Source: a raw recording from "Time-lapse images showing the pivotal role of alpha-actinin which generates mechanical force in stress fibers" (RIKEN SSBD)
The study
The authors use shRNA to deplete the actin crosslinker alpha-actinin (all four isoforms) in mouse C2C12 myoblasts and compare these cells with cells expressing a non-targeting shRNA. The dataset holds confocal time-lapse of stress fibers, FRAP of GFP-actin, and phase-contrast migration movies on glass or soft (2.3 kPa) gel. Files named actKO are knockdowns, not knockouts.

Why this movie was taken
It is one of many recordings in a single-cell migration assay, collected to compare knockdown and control cells on the two substrates. This one shows living knockdown cells seeded sparsely on fibronectin-coated glass and grown overnight. Grey is phase contrast; there is no fluorescent marker. There are 25 frames, 10 min apart, from 0 to 240 min, at 0.441 µm per pixel (field 353 x 265 µm). No stimulus or drug is recorded. Only one of 7 focal planes, 2 µm apart, is shown throughout, so parts of cells may be out of focus. Contrast is fixed, bright halos can clip, and drift and background are uncorrected. Brightness changes across the whole field are probably instrumental, and stationary blurred rings or shading are probably optical or out-of-focus material (both inferred).

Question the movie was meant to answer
How do alpha-actinin knockdown myoblasts behave and move on glass over four hours?

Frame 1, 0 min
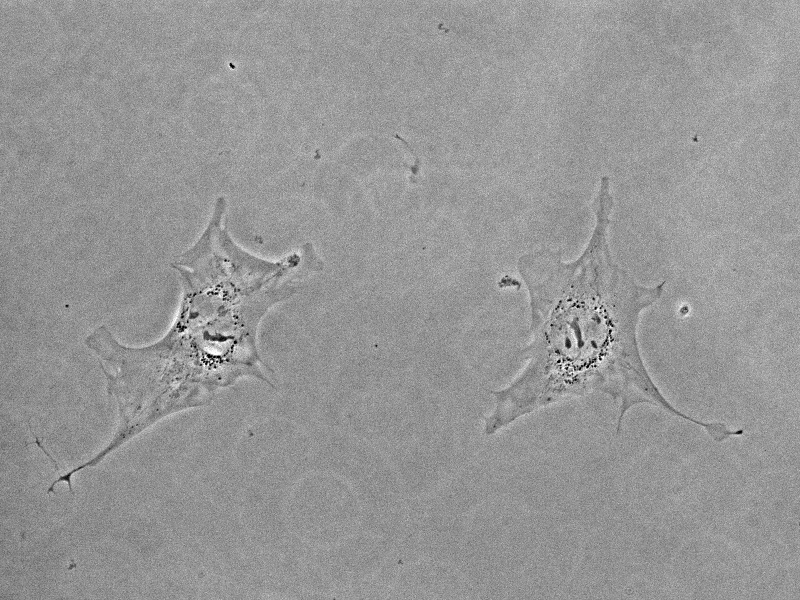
Two mouse myoblasts with alpha-actinin depleted are each spread alone on fibronectin-coated glass, so their movement depends on their own cytoskeleton and adhesions rather than on contact with neighbours. A crawling myoblast normally pushes its front out by actin polymerisation, grips fibronectin through integrin adhesions, pulls with myosin II along stress fibers and releases its rear. Alpha-actinin crosslinks actin filaments in stress fibers and helps tie them to adhesions. Losing it could therefore change how force is built, held and released, and the movie asks what that does to shape and migration on a rigid surface.

At the start both cells are flat, well attached and multipolar. Their edges curve inward between anchored tips, the shape expected of a cortex under tension, so knockdown has probably not abolished contractility. Each nucleus holds dark nucleoli and is ringed by dense granules, possibly lipid droplets or lysosomes. The left cell tapers into a long process with branched, fiber-like ends, which could be a trailing tail; the right cell holds several arms, one a thin process with a small flared tip. Neither shows one dominant broad lamellipodium, so direction cannot be read yet. Stress fibers and adhesions are not labelled, and one frame cannot show movement.

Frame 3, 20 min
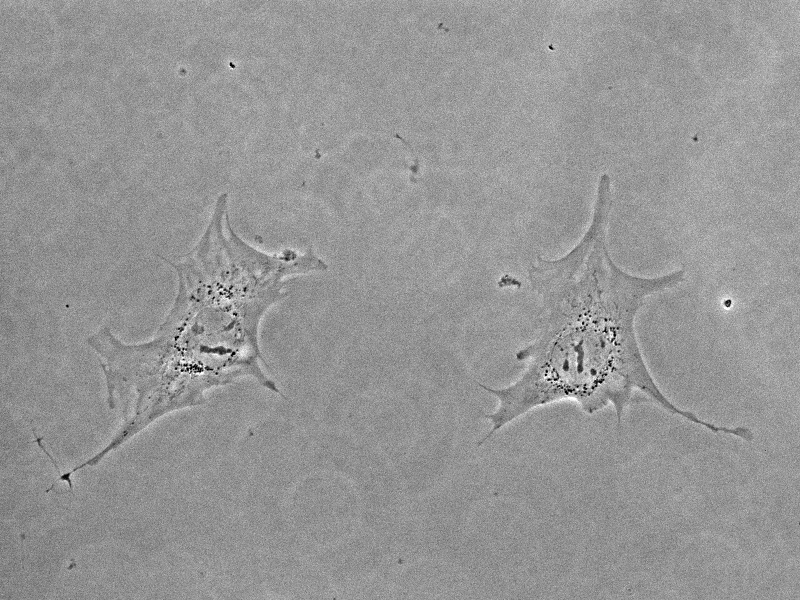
The knockdown cells are remodelling their edges and shifting their nuclei while most of their long anchors hold, so internal forces are rearranging the cell interior more than carrying the whole body forward. The right cell's nucleus moves about 11 µm toward its lower margin, mostly in the first 10 min, and the granule ring travels with it. The left nucleus shifts about 6 µm in a similar direction. Actomyosin or microtubule motors pulling on the nucleus could do this; the frames cannot separate them.

The right cell also tests new ground. Its upper right arm spreads into a fan by 10 min, then narrows by 20 min into a tapered arm that keeps most of the reach it gained, as expected if actin-driven protrusion is followed by tension. A small lamella appears beneath the nucleus, while the left flank draws in and leaves a short stub, suggesting local adhesion release. The left cell's branched process stays attached, but its nucleus is not clearly moving away from it, so calling it a trailing tail remains unsupported.

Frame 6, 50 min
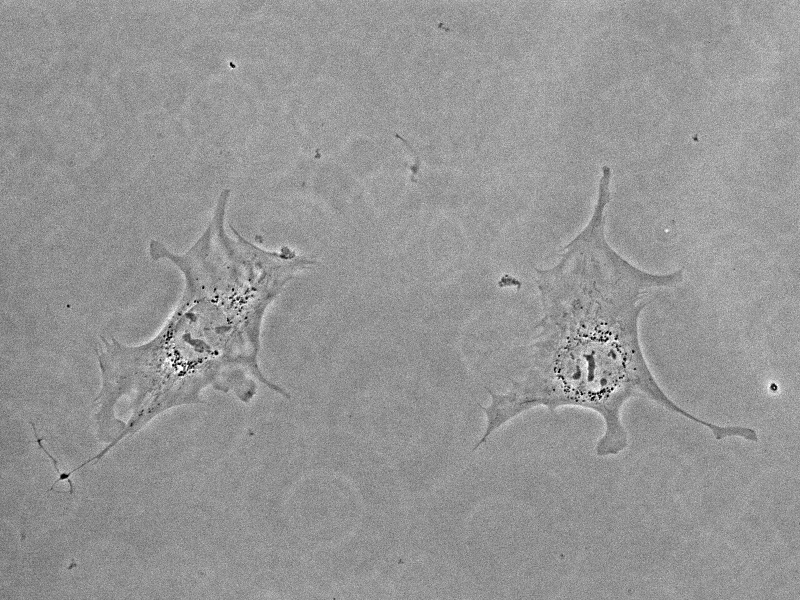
The knockdown cells now build new arms by a common route: a thin spike reaches out first, then its tip spreads. Below the right nucleus, the earlier small lamella withdraws by 30 min while the neighbouring spike lengthens; the spike gains a flared end by 40 min and a broad foot by 50 min. The left cell's thin upper-left spike likewise becomes an arm with a rounded, spread tip. Probably bundled actin probes first, then new adhesions stabilise it and branched actin widens the end, so neither step appears to be blocked by the depletion.

The left cell also extends a lobe along its lower-left flank, nearly enclosing a gap beside the long process. That process stays anchored but thins to a thread near its tip, consistent with a tethered retraction fiber. Both nuclei shift only several micrometres, in different directions, while old arms persist. Competing protrusions and retained anchors may therefore be limiting net travel, though without control cells this cannot be assigned to alpha-actinin loss.

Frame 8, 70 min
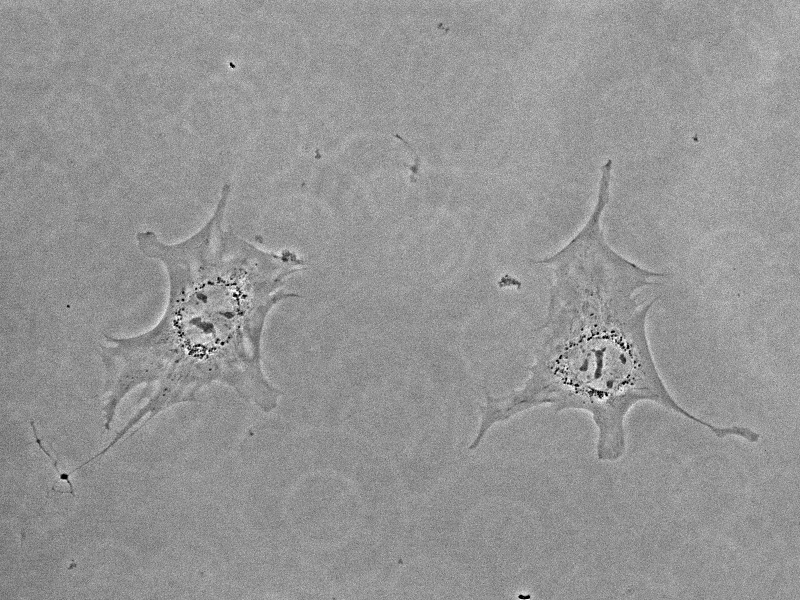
The left cell is now shifting its interior away from its long process. Its nucleus moves roughly 8 µm toward the opposite side, mostly by 60 min, and the granules, previously clumped at its two ends, form a more even ring. Meanwhile the base of the process draws back and leaves a longer thread to the fixed tip, and the lower-left lobe meets the process by 60 min, then shrinks away, reopening the gap. This strengthens the trailing-tail reading I doubted earlier, although the tip has not released.

On its lower-right side, the same cell's lobe merges with the neighbouring spike into a broad lamella by 60 min, then narrows to one foot, as if adhesions survive only at its end.

In the right cell, the upper-right arm shortens and narrows, and the ragged left flank pulls into a smoother curve between anchors, while the lower foot thickens into a column. Contraction and local release probably pay for this growth elsewhere. Its nucleus shifts only about 4 µm more, but the drift is adding up: it now lies about 17 µm from where it began. The long lower-right arm still holds, so the interior is moving ahead of the anchored margins.

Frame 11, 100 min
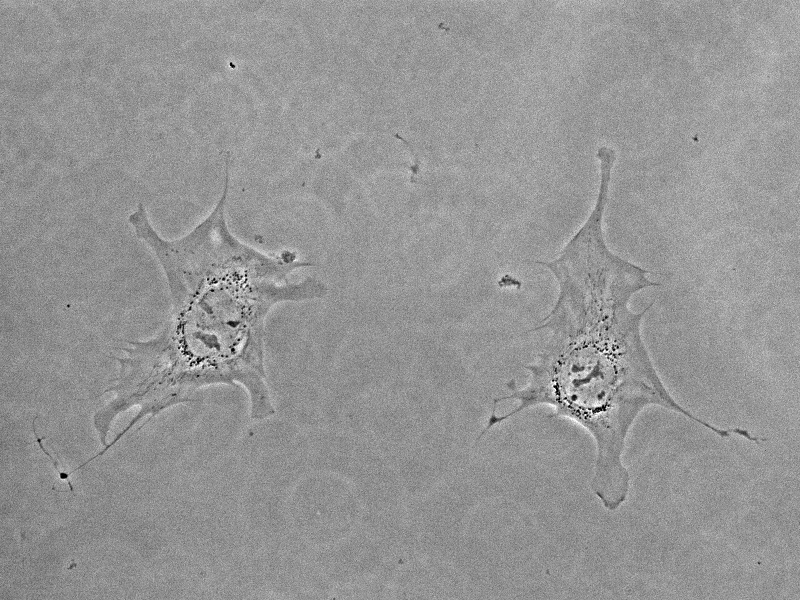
The right knockdown cell is starting to favour one long axis over its side arms. Its lower foot advances steadily, about 22 µm in 30 min, while the upper arm lengthens slightly and flares at its tip. Meanwhile the left arm withdraws into dark, narrow strands and the lower-right arm's end thins to a beaded thread, as if adhesions are peeling away. The nucleus follows the advancing foot by only about 7 µm while also slipping sideways, and it turns about 60°: its whole set of nucleoli swings clockwise, the bar-shaped one going from upright to oblique. Granules spread out behind it toward the upper arm, suggesting reorganised internal transport or flow. Polarity may be emerging, but opposing anchors still hold the body.

The left cell repeats the spike-then-spread route: a right-hand spike swells by 80 min into a rounded lobe that keeps lengthening, while the upper arm tapers to a thread. The lower-left lobe touches the long process at 80 min, withdraws, then reaches it again by 100 min. This renewed protrusion, and a nucleus that drifts about 5 µm back the way it came, weaken my trailing-tail reading.

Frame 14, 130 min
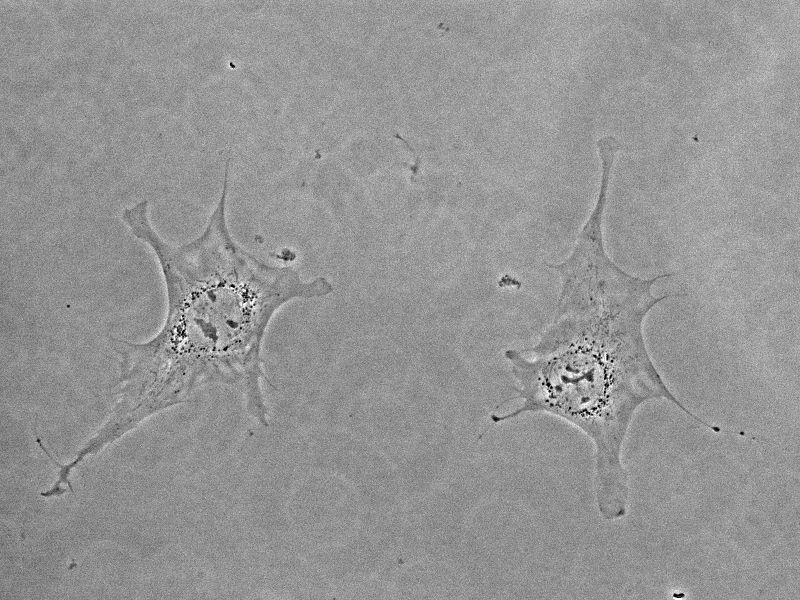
The left knockdown cell has turned its supposed tail back into a growing process, so my trailing-tail reading was wrong. Its lower-left lobe closes the gap beside the retained thread, follows it to the dense bead by 120 min and absorbs it, then spreads a small foot beyond by 130 min, an advance of about 35 µm. The thread probably served as a ready-made adhesive track for actin-driven protrusion. The shaft then narrows behind the foot, as if tension follows attachment. Meanwhile the nucleus shifts only a few micrometres the other way, granules draw out along the same axis and then regather, and the lower-right foot shrinks to a ragged taper.

The right cell's polarity has not strengthened: its lower foot gains only about 4 µm, and its nucleus drifts about 5 µm sideways, toward a new blunt lobe on the left flank. Its lower-right thread leaves separated beads, consistent with a thinning retraction fiber. Both cells redistribute protrusions without carrying the body far.

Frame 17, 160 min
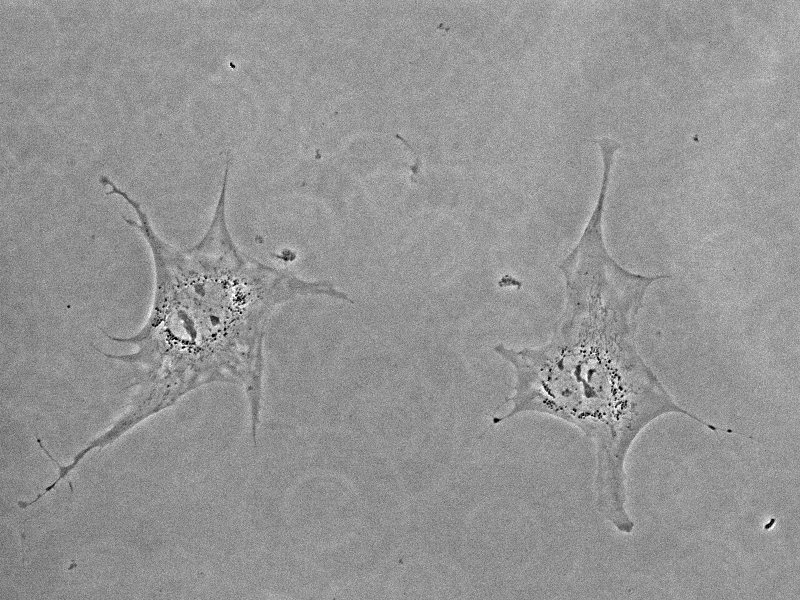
The left knockdown cell collapses three spread arms almost together, while their tips hold or keep advancing. Its upper-left, right and lower-right arms all carry rounded lobes at 140 min; the lower-right narrows to a point by 150 min, and all are thin tapers by 160 min. The upper-left tip still gains about 17 µm and leaves a side stub where a lobe edge had been. The same thinning reaches the foot on the long process, now a beaded thread about 9 µm further out. This near-simultaneous change suggests a cell-wide rise in contractility or loss of branched actin, with adhesions surviving mainly at the tips; tension is not measured here. Its nucleus shifts about 8 µm toward the left flank, where the edge retracts between two spikes.

The right cell's foot advances about 9 µm while narrowing, and its left lobe spreads. Its nucleus hardly moves but rotates, its nucleoli turning together. Cytoskeletal forces therefore probably apply torque without moving the cell.

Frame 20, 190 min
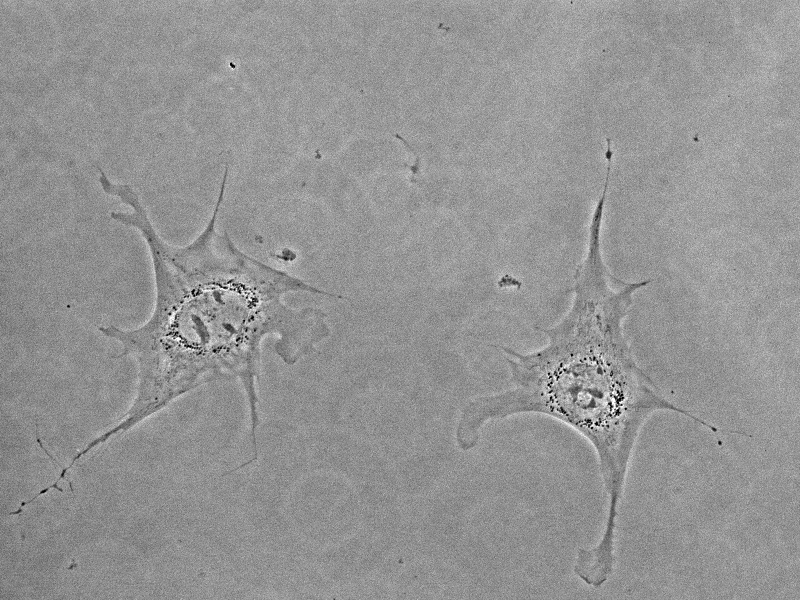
The right knockdown cell regains a long axis, though a rival arm grows too. Its lower foot advances about 27 µm and widens while the shaft behind narrows, and the opposing upper arm loses its flared tip and shrinks to a thread with a dense bead, as if peeling to a last adhesion. Granules gather toward the foot by 180 min. The nucleus follows by about 6 µm between 180 and 190 min and the granules regather around it. It has turned about 120° more in the same clockwise sense, and its nucleoli are fainter by 190 min, which the left nucleus does not share. The left arm also extends about 17 µm, so pull remains divided.

The left cell's collapse was brief: by 170 min a new lobe emerges between two thinned arms and becomes a broad, ragged lamella, probably driven by branched actin. Its nucleus shifts about 7 µm that way. At the upper left, the side stub swells but stays a separate short arm, while the neighbouring shaft widens outward along the beaded thread and reaches its tip by 190 min, a second case supporting threads as protrusion tracks. Elsewhere the arms thin further, yet their tips stay attached.

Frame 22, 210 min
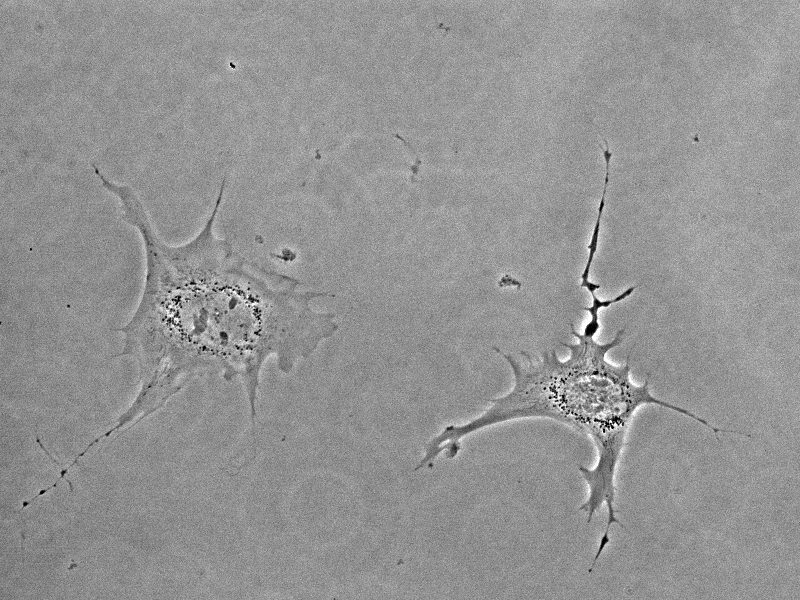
The right knockdown cell pulls in from its edges while its nucleus changes, and together these point to the start of mitosis rather than to another cycle of arm retraction. Its lower foot collapses first, into a dense strand by 200 min. The upper body margin then draws back about 25 µm by 210 min, leaving a thick, beaded, branched strand and deep scallops between pinned spikes, as if cytoplasm retracts faster than the tip adhesions release. The left arm nevertheless extends about 25 µm before narrowing. The nucleoli fade through 200 min and by 210 min give way to a mottled texture, as condensing chromatin would; the left cell's nucleoli stay sharp, so focus is not the cause. A nuclear outline remains, which fits prophase: in HeLa cells rounding begins about 6 min before the nuclear envelope breaks down, with myosin II gathering at the retracting margins [PMC3763371]. A strong migratory contraction cannot be excluded without a chromatin label, and force is not measured here.

The left cell does the opposite, with its right-hand lamella widening and engulfing thinned arms. Its long thread's tip slips inward about 6 µm, showing that this anchor can yield, while the nucleus hardly moves.

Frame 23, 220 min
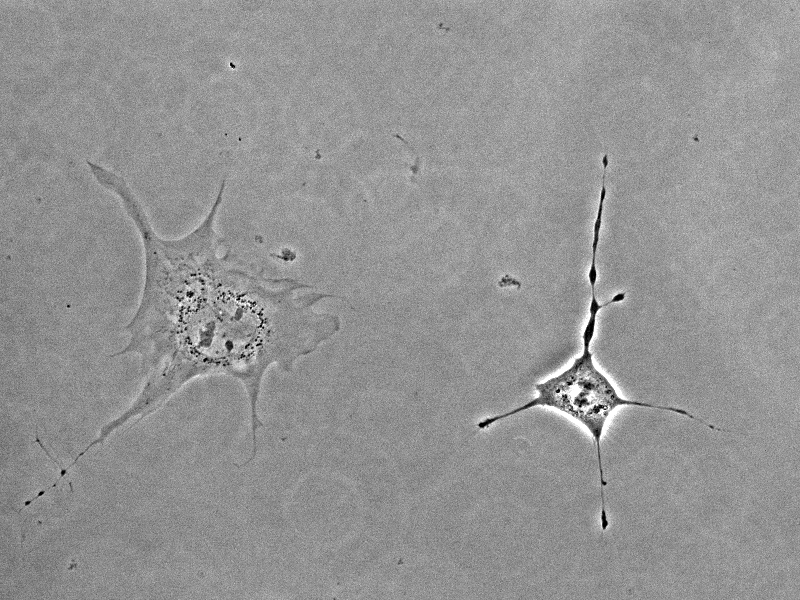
The right knockdown cell is rounding up, almost certainly to enter mitosis, as its fading nucleoli suggested. Within 10 min its flat, scalloped body draws in on all sides to a thick, bright-edged diamond about 36 µm across, still centred near the old nuclear position. The nuclear outline is no longer clear, and dark clumps lie among the granules, possibly condensing chromosomes. In other cells, CDK1-cyclin B1 drives focal adhesion disassembly at mitotic entry [PMC9106588] while cortical myosin tension rises [PMC3763371], leaving retraction fibers as anchors. Here, four thin strands remain, while the left and lower tips slip inward about 34 and 21 µm. Apoptosis or extreme contraction could look similar, but blebs and fragments are absent; chromosome alignment or cleavage would decide it.

The left cell stays spread and refills its long process partway along the thread. Its granules extend toward the upper left and partly outline a second clearing beside the nucleus, a rearrangement of unclear cause.

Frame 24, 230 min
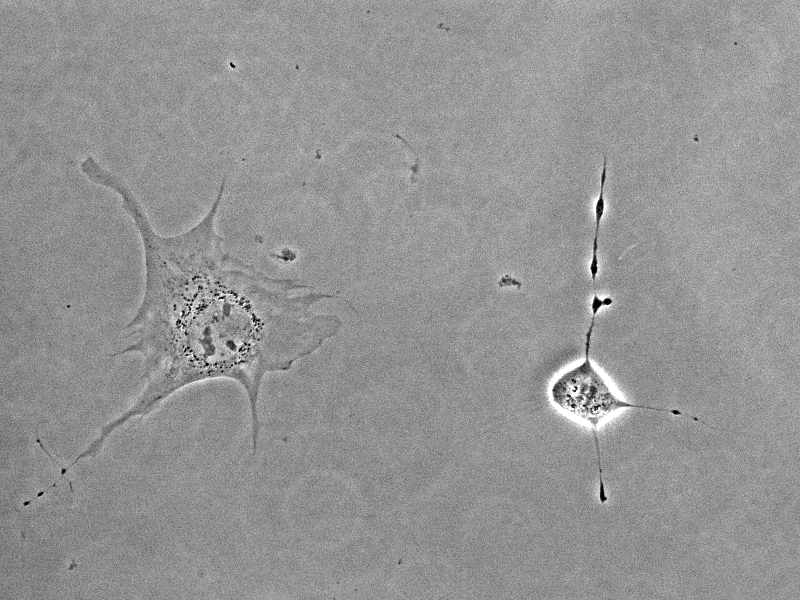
The right knockdown cell continues to round, and its anchors are yielding unequally. Its left arm, about 28 µm long at 220 min, is gone, and the flank that held it is now a smooth, convex curve. The body shrinks from about 36 to 30 µm across and its phase halo brightens, as expected of a thicker cell with a tense cortex. The lower tip slips inward another 12 µm but stays tethered, while the upper strand's thick base empties, probably into the body, leaving isolated beads joined by barely visible thread. The right thread holds its far end. Dark clumps remain scattered, with no nuclear outline, metaphase plate or furrow, so mitotic entry is favoured but unproven; there are still no blebs.

The left cell stays spread, so this rounding is not shared. Its long process refills roughly 12 µm more of the thread, again using it as a track, and its upper-left tip flares into a foot. The granules regather around the nucleus, with an excess on its upper-left side, so the second clearing was transient.

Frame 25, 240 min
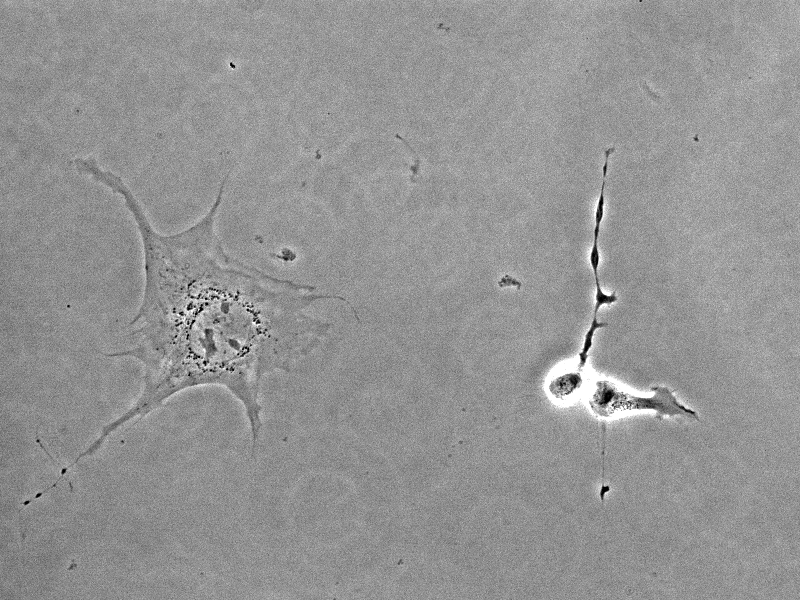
The right knockdown cell divides, which settles the doubt over its rounding: it was entering mitosis. In 10 min its single body becomes two, separated by a bright cleft, each with a dark mass that is probably still-compact chromatin. Chromosome separation and furrowing fell between frames, and a bridge could still join the daughters. Depletion therefore did not block rounding or cleavage in this cell, though some alpha-actinin may remain.

The daughters respread differently. One stays compact beneath the upper strand, which thickens near it and sprouts a new side stub. The other has already spread about 35 µm along the line of the retained right thread, its ragged lamella ending near where a bead lay 10 min earlier. In other cells, daughters respread along retraction fibers into their mother's footprint [PMC7614879], and this daughter fits that. A thread alone is not enough, however: the compact daughter still has the upper strand, and the lower thread, which meets the spread daughter, remains unfilled.

The left cell stays spread and anchored while its right-hand lamella becomes ragged and draws back slightly, so its protrusions keep turning over with little net travel.

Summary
Isolated alpha-actinin-depleted myoblasts on fibronectin-coated glass remodel constantly but mostly stay anchored. Thin spikes, probably bundled actin, reach out and widen into feet (right cell, 20-50 min). Tension then probably narrows the arms while adhesions persist at their tips. The left cell's long process thins to a thread by 70 min, but new protrusion follows that thread and passes its bead by 120-130 min. Several of its spread arms collapse between 150 and 160 min, and a fresh lamella replaces them by 190 min.

The right cell extends and withdraws competing arms as its nucleus drifts and rotates. Its nucleoli fade from 190 min, its foot collapses by 200 min and its body retracts by 210 min, probably already in prophase. It rounds by 220-230 min and is two daughters at 240 min, one already spreading along the line of a retained thread. Protrusion, retraction and division therefore all continue, with arms replaced faster than the body is carried forward. Actin, adhesions and forces are inferred, not labelled.

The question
This movie answers the question partly. The knockdown cells are multipolar, with active edges and little sustained travel. The left nucleus ends about 7 µm from its start after wandering back and forth. The right nucleus drifts slowly but cumulatively, about 27 µm toward the lower margin by 190 min. Rival arms and lasting tip anchors plausibly limit movement (160 and 190 min). Mitotic entry ends the right cell's migration record at about 200 min. In two non-targeting control movies of the same dataset, nuclei end about 33 and 73 µm from their starts, but in another knockdown movie one ends about 63 µm away, so the groups overlap in this handful of cells. The controls also form many arms, spread tips and long tethered threads. Neither the multipolar shape nor the low travel can therefore be assigned to alpha-actinin loss here, and residual protein is unmeasured.

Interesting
1. Retained threads become tracks for regrowth (left cell 120-130, 190 and 220-230 min; daughter 240 min). They may preserve adhesions and so bias cells toward ground already held. Another knockdown cell and a control cell also extend arms along threads, so reuse probably does not need the depletion. I am fairly sure of the reuse, but not of the cause. Label integrin or paxillin and membrane, cut threads by laser, and compare regrowth with controls.

2. Both nuclei rotate with little travel, in the same clockwise sense. The right one turns roughly three quarters of a circle between 70 and 190 min, the left one about 90° over the whole movie. Because the left cell does not divide, rotation need not be a prelude to mitosis. Dynein or actin flow could apply the torque; the shared sense may be chance in two cells. I am sure of the rotation, not of its cause. Track nuclei in many knockdown and control cells, inhibit dynein, and disrupt nucleus-cytoskeleton linkage.

3. The daughters respread unequally while their chromatin probably remains compact (240 min). Daughters elsewhere respread along retraction fibers [PMC7614879], and one does so here along the right thread. Yet the compact daughter also keeps the upper strand, and the spread daughter leaves the lower thread unfilled. What differs may be the adhesion at each tip or the division axis. This is one division in one focal plane, so confidence is low. Image chromatin, membrane and integrin every minute, and use micropatterns or thread ablation.

